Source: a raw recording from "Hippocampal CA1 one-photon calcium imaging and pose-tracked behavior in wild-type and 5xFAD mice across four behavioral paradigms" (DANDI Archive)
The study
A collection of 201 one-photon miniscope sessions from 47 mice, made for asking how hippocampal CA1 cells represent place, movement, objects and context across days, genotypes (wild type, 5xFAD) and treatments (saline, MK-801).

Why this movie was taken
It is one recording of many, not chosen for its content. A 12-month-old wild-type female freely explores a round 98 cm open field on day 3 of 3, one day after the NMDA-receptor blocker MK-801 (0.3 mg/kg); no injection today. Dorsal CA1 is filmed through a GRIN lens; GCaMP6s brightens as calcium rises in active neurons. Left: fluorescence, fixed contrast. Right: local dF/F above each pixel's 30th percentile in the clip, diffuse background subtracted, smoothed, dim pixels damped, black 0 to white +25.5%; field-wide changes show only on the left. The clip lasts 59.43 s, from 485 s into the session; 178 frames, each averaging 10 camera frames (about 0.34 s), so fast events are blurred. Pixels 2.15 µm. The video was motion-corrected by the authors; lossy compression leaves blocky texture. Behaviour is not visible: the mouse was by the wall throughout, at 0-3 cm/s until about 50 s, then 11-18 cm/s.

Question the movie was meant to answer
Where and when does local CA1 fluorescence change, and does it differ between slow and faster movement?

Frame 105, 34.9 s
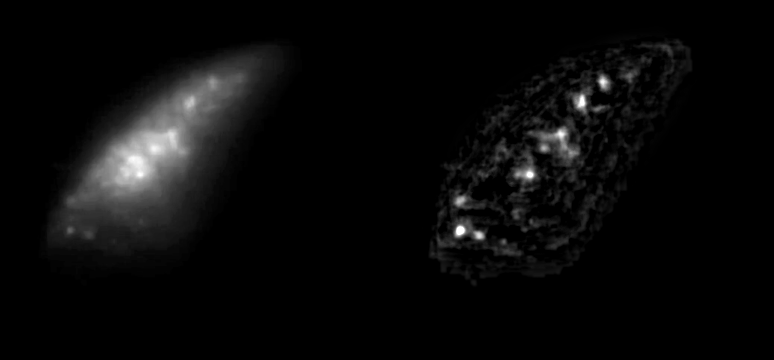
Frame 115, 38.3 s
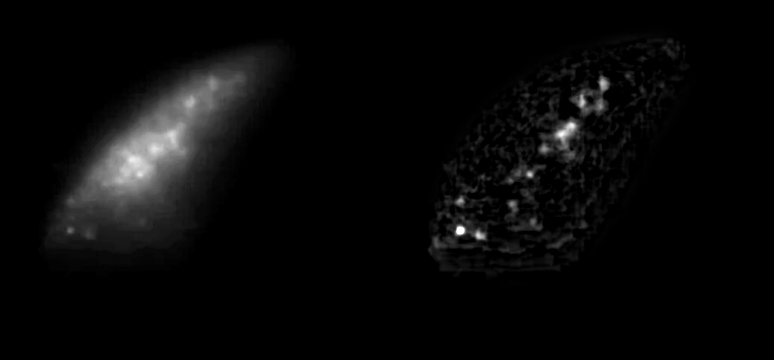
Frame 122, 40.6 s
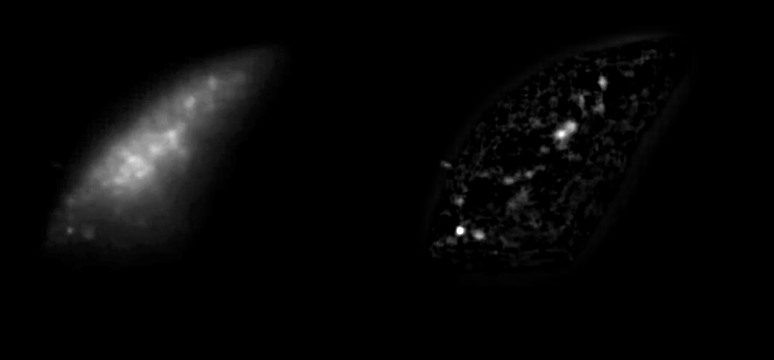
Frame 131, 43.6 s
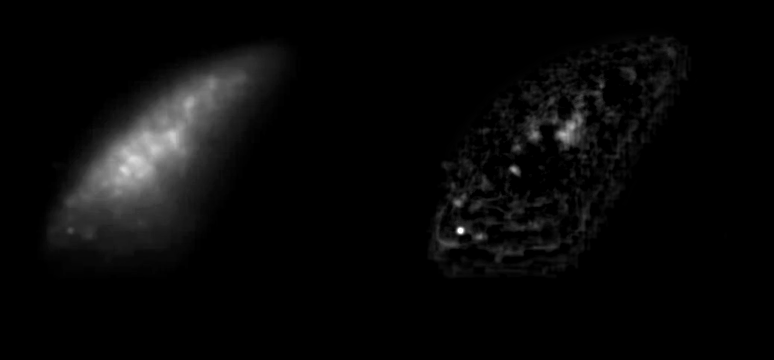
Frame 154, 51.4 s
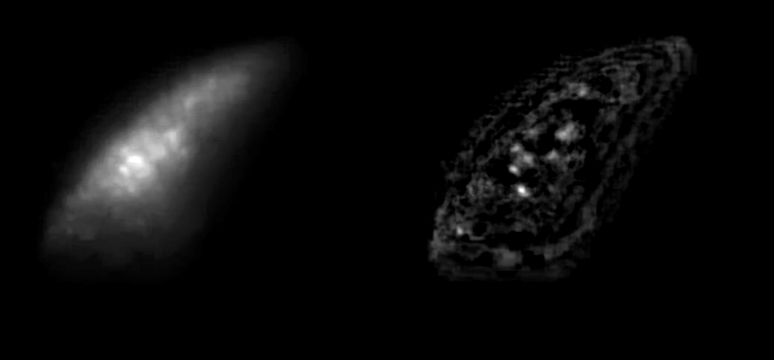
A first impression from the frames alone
Dim-end cells ignite together, then decline almost linearly over about 15 s. Seen: three neighbouring foci switch on within roughly a second near 34.2-34.9 s. Raw values in the notes for the brightest are about 85% of peak at 38.3 s, 75% at 40.6 s, 50% near 44 s and 25% by 50 s. That is a roughly constant loss of about 5% of peak per second, closer to a straight line than an exponential, and its neighbour falls in near parallel until about 44 s. The foci stay compact as they dim, which argues against simple defocus. Established: GCaMP6s decays over a second or so after brief firing, and overexpressing or nuclear-filled cells can have slow kinetics. Inference: candidates are firing that ramps down jointly, calcium clearance limited by saturated extrusion or buffering, or indicator-overloaded cells. A linear, shared decline is not explained by a single burst and normal decay. An astrocytic event is less likely because the rise is so fast.

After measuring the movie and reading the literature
Brain-cell calcium flashes that fade unusually slowly
Three neighbouring spots in a mouse hippocampus lit up within about half a second, together with spots elsewhere in the view, and then faded at different slow rates; the brightest took 8 s to halve, among the 3 slowest of 97 clean flashes measured in six recordings, and the movie cannot tell slow calcium clearance from continued firing.

What could not be tested comes first: the cause. There is no histology, no electrophysiology and no full-rate trace, and the brightest cell has a single event. My attempt to find the same cell firing on another day failed: a slow event near cell B the day before is centred about 8 µm away although the sessions align, so it may be another cell.

What is seen is narrower. Three of three soma-sized spots at the dim end rise within about half a second. The brightest, A, stays compact and halves in 8.1-8.4 s after local background correction. Without correction it halves in 5.4 s, so background handling affects the figure. Among 97 clean, isolated events in six movies, A is one of six at 7 s or more and one of three at 8 s or more. It is an extreme member of a broad range; medians run from 1.3 s in one mouse to 3-5 s in most movies. The published mean for GCaMP6s in CA1 of freely moving mice is 2.5 +/- 0.9 s.

The first reader's shape is only partly right. A is slightly better fitted by a line for its first 8-14 s with one correction, but the whole tail is convex and far better fitted by an exponential. Against my reading, all five foci examined have a flattened early fall (exponents 1.23-1.32), which a single exponential does not give; only A's was checked against simulation. The decline is not closely shared: the three half-falls differ, and A-B residuals correlate only 0.27. Nor is the event confined to the dim end: two bright-band foci rise with it, and 9 of 34 detected peaks fall in one 4 s window, just above a 95% chance limit.

Averaging ten frames blurs events to 0.34 s and may merge bursts inside the decline, so it could smooth repeated firing into a ramp; it cannot create a 15 s tail. Lossy compression and the same processing left 1.3 s events in F48 intact. The right panel saturates, so the left was used. Excerpting limits A to one event.

Two explanations remain, both inferred: slow calcium or indicator clearance (about 55%) and firing that ramps down (about 35%). A 12 s kernel needs no later firing; a 3 s kernel, nearer the published decay, needs it until 50 s. Long decays in nuclear-filled neurons are in print, but A's near-zero resting contrast gives no sign of overfilling. Full-session, full-rate traces of A and B would decide. The claim applies to these three foci only.

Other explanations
1. Firing that continues and ramps down (about 35%). For: flattened early fall; with a 1.5-3 s kernel, close to the published 2.5 s half-time, drive is needed in 42 or 37 of 42 later frames. Against: no visible separate bursts; unequal half-falls and weak A-B residual correlation argue against a shared ramp, but not against separate ones. Test needed: unaveraged traces with a cell-specific kernel. Not runnable here.
2. Saturated extrusion or indicator (overlaps the main explanation, not counted separately). For: flat early fall. Against: convex tail. Untested.
3. Artefact of background, display, motion, focus or bleaching (about 5% for the slow event). Right panel saturates at A (255 from frame 104); left does not (peak 122). Background matters to timing: uncorrected half-falls are shorter (5.4, 3.4, 2.0 s) and A's t75/t25 ranges from 0.22 to 0.32 (exponential 0.21, line 0.33), so near-linearity itself could be partly produced by correction.
4. Indicator microwave (about 3%). Published speed 5-25 µm/s; A and E, about 250 µm apart, rise within 0.1 s.
5. Astrocyte (about 2%). Soma-sized, rapid rise; identity untested.

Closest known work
Nearest: PMC7215472 (opened, passages). GCaMP6s in CA1 of freely moving mice, one-photon: mean decay half-time 2.54 +/- 0.94 s; it also states, citing earlier work, that nuclear-filled neurons have long decay times. Same indicator and region; A is slower and filling is not shown. PMC7084697 (opened, passages): same GCaMP6s value. Left as new: only one event with a flattened early fall, cause unknown.
PMC8775446 (opened, passages): CA1 miniscope, AAV-DJ-CAG-GCaMP6s; events fitted by fast rise and slow decay; no joint linear decay in the passages read.
PMC9699699 (opened, passages): nucleus-filled neurons have abnormal spontaneous calcium activity; cortex.
PMC5904127 (opened, passages): nuclear GCaMP accumulation and disturbed L-type channels; no long CA1 decays in what I read.
PMC11265795 (opened, passages): AAV-induced hippocampal microwaves, plateau-like but slowly moving.
PMC10998915 (opened, passages): GCaMP6s and seizures in dentate gyrus; different.
PMC5138832 (opened, passages): GCaMP6f half-time 9.4 s in ATP-stimulated HEK cells; slow tails arise from prolonged calcium.
PMC11592077 (opened, passages) and PMC12483510 (opened, passages): CA1 imaging; no matching result in the passages read.
PMC7072216 (search result only): persistent firing in CA1 cells; a lead.

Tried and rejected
- B firing alone and slowly in S2: withdrawn; centre differs by about 8 µm although sessions align.
- Strict linearity over the tail: rejected; early near-linearity of A kept.
- Dim-end-only ignition: rejected; D and E join.
- Motion and focus: rejected.
- Deconvolution as arbiter: uninformative; the answer follows the assumed kernel.
- Loose census: half-falls >=7 s in 8/21, 13/25, 7/42, 0/25, 14/62, 4/59; contaminated by drift and repeats, replaced by the strict filter, which is selective (97 events kept) and itself favours high-contrast isolated cells.
- Stretched-exponent census: not usable for F31 (quartiles 0.49-1.42 and 0.58-2.95).
- MK-801 link: not testable; one animal per condition or few.

